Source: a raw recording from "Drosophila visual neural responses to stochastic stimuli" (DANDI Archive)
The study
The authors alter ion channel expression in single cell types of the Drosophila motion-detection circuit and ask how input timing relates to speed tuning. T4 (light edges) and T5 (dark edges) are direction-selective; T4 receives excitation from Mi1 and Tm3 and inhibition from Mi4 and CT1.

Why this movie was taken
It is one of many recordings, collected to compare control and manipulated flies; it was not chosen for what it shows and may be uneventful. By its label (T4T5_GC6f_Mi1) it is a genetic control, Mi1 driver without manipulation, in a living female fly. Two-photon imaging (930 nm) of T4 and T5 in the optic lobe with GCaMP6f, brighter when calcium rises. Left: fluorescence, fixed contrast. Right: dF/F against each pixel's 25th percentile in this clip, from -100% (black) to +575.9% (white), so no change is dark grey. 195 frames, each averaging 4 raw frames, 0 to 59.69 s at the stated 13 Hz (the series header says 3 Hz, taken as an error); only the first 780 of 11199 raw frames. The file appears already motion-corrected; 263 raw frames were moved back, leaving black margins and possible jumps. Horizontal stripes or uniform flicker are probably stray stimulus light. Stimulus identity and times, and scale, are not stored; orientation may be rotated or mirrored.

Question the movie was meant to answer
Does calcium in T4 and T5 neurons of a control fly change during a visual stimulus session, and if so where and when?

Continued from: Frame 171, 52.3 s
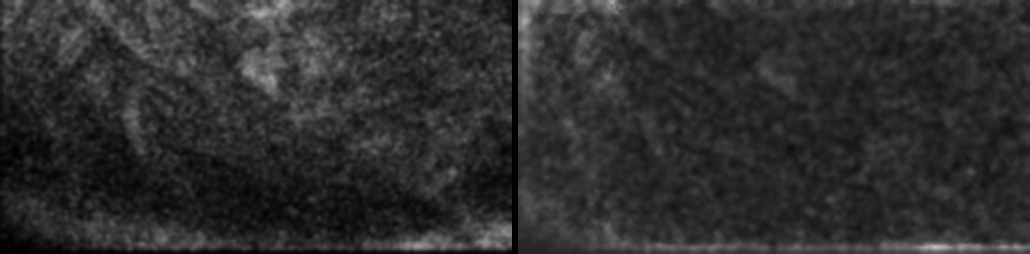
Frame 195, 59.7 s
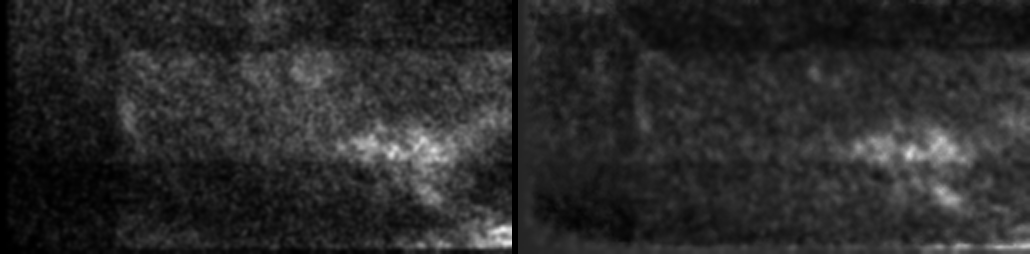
T4 and T5 rest near baseline for several seconds, and the clip closes as a new travelling response begins. The mid-field cluster is already near baseline by 52.9 s, and little stands out until the corner strands rise gradually from 56.3 s to about 0.8 above baseline at 58.2 s. A long, thin neurite, probably an axon or bundle, runs toward the margin by 58.2 to 58.5 s, when the tissue is also slightly offset.

At 59.4 s a hooked band wrapping a dim gap lights up near the far margin, and at 59.7 s convoluted, strongly fluorescent profiles and a separate elongated spot appear beside it. Strands, hook and profiles repeat the order of 8.3, 11.4 and 11.7 s, 48 s later, and the final frame closely matches the one at 11.7 s. Repeating this order after a fixed interval suits a stimulus cycle better than chance movement, and other flies start responding at these times as their stray light rises. T4 is therefore probably being excited by a light edge again. Dim strips show that the last average mixes differently displaced frames, and no decay can be seen.

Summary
T4 and T5 neurons compute the direction of moving light and dark edges. T4 does so by comparing fast excitation from Mi1 and Tm3 with offset inhibition from Mi4 and CT1. Depolarization admits calcium, which GCaMP6f reports with a slower decay.

In this control fly, calcium rose in waves that crossed the labelled arbors, separated by quieter seconds. The first began in the corner strands at 8.3 s and swept from the far margin to the neuropil edge and corner side at 11.4 to 13.5 s; a weaker one took the same direction at 23.7 to 24.9 s. The next two ran the opposite way, at 32.6 to 35.4 and 45.8 to 47.1 s. At 59.4 to 59.7 s the first pattern began again, 48 s after it was first seen. Each wave moved at roughly a fifth of the field per second, and most places stayed bright for about 0.6 s. Neurites near the far margin also held sustained signals at about 14.5 to 22 and 36 to 44 s. Large sideways jumps left the tissue pattern in register and are probably errors of the stored motion correction. Smaller real movements remain possible, especially at 24 and 40 to 44 s.

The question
Yes: T4 and T5 calcium very probably changed with the stimulus. Mainly mid-field arbors and their fibres responded, at about 8 to 14, 24 to 25, 32 to 35, 45 to 47 and 56 to 60 s. Three observations support this over focal movement: the waves travel in order and reverse direction, the first pattern returns after 48 s, and other flies of this dataset, including a steadier control, brighten at nearly the same times. Stray light in those flies rises slowly around 8 to 13, 32 to 37 and from 57 s, and falls around 21 to 26 and 45 to 50 s. This suggests light edges driving T4 and then dark edges driving T5, but the stimulus is not stored and both cell types carry the same label, so the assignment is inferred. Depth change could still alter amplitudes, and layers and speed tuning cannot be read here.

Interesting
First, the order of activation reversed between the first pair of waves and the second pair. Retinotopic arbors swept by edges in opposite directions would do this, with different direction-tuned subtypes contributing in each. I am fairly confident of the reversal, less of the subtypes; stimulus records and images of the lobula plate layers would test it.

Second, responses to rising light looked stronger than those to falling light. T4 may respond more strongly than T5 to these edges, or its arbors may be better placed in this plane. I favour neither; repeated edges with T4 and T5 labelled separately would decide.

Third, the far-margin neurites stayed bright while the display was probably steadily bright, most intensely at 39.4 to 43 s, when other flies showed no response. Sustained local activity or a slow depth change could explain it. A calcium-insensitive red label with volumetric imaging would separate them.

